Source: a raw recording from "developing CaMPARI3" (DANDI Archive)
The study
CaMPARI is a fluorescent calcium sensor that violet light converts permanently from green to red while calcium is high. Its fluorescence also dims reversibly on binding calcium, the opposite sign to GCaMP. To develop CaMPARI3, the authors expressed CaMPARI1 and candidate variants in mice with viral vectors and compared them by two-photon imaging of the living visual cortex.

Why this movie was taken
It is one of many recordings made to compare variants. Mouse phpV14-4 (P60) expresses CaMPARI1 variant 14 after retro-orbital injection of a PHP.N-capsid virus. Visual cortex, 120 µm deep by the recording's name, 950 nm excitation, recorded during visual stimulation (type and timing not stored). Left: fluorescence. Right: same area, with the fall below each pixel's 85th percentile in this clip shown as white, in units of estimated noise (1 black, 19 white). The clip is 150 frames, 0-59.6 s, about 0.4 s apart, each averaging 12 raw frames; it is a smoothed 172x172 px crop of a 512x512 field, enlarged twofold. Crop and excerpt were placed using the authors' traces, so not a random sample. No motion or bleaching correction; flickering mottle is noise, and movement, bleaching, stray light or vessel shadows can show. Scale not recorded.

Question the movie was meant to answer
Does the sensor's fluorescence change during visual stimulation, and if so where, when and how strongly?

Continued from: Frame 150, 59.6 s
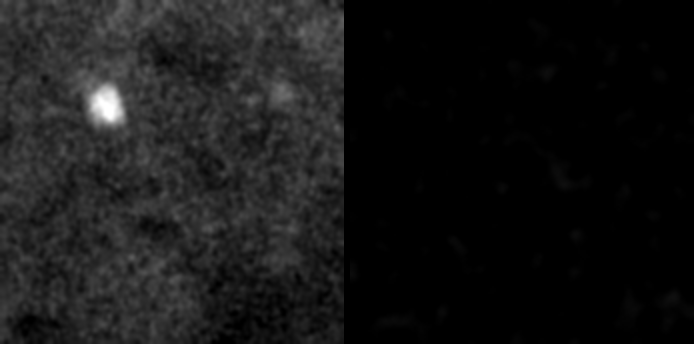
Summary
Variant 14 couples a fluorescent protein to calmodulin and a calmodulin-binding peptide. When a neuron fires, calcium entering through voltage-gated channels should bind the sensor and dim it, and fluorescence should return as pumps and exchangers clear the ion.

One bright body, probably a neuronal soma, stayed near rest until about 10 s. From 10.4 s the whole field dimmed slightly, soma included. From 12.0 s the soma fell much faster than its surroundings, reaching a minimum about a third below its resting brightness at 13.6-14.0 s. A neighbouring strand, probably a dendrite, and the neuropil dimmed over the same seconds and recovered sooner. The soma was half recovered by about 17.6 s, slipped back at 20.0 s, was near rest at 26.8 s, and first regained its full starting brightness at 37.2-37.6 s. Smaller dips came at about 28.8, 33-35, 40.4, 44.8 and 55.2 s. Those at 33-35 and 44.8 s were largely shared with the field; the one at 55.2 s was almost confined to the soma. Lasting bleaching or photoconversion was not appreciable. The weakly labelled bodies gave no response separable from the field's fluctuations.

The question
The movie answers this partly. Fluorescence does change: one soma dims strongly and reversibly. The 12.4 s frame shows the fall developing, 13.6-14.0 s its peak, 16.4 s the partial recovery, and 37.2 s the return to baseline. The peak is at least 19 noise units, where the map saturates, and roughly a third of the cell's displayed fluorescence; background is included and the cell's centre is clipped at rest, so the true fraction is probably larger. The neuropil was not silent: it fell by about six per cent at the same time. Neuropil calcium, blood volume or axial movement could cause this, and it must contribute to the soma's fall. Activity-independent GFP in mouse visual cortex also darkens at grating onset (PMC12119086). Calcium in the soma is still the likeliest cause of the excess, because between 15 and 18 s the soma stayed strongly dimmed while the neuropil had largely recovered. The smaller dips are unproven. Because stimulus timing is missing and there is one large event, the movie cannot show that vision caused it. Nor can one cell rank variant 14 against the others.

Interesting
1. The large transient falls steeply in about two seconds but recovers over roughly twelve, while the 55.2 s dip mostly ends in about 1.6 s. Purified CaMPARI1 releases calcium at 0.29 per second, a half-time near 2.4 s (PMC6202339); variant 14's rate is not known here. Prolonged firing, load-dependent calcium clearance or activity-driven acidification of the sensor could explain the tail. I am confident of the asymmetry, not its cause. Simultaneous electrical recording, plus a calcium-insensitive variant as a pH control, would separate these.

2. The whole field dims with the soma at 10.4-14 s, in rough proportion to local brightness, and the presumed dendrite's fade from about 14.0 s follows the field rather than the soma. Neuropil activity, blood-volume change and movement all fit, so faster dendritic clearance is not shown. Faster, motion-corrected volume imaging with a calcium-insensitive marker in a second channel would test it.

3. The large event and the dips at 28.8, 40.4 and 55.2 s fall roughly 12-15 s apart, but there are others between them, at 20.0, 33-35 and 44.8 s. The spacing could be repeated drive with adaptation, spontaneous activity or chance. Confidence is very low. Aligning many trials to stimulus onset, with blank trials and independent motion measurement, would decide.

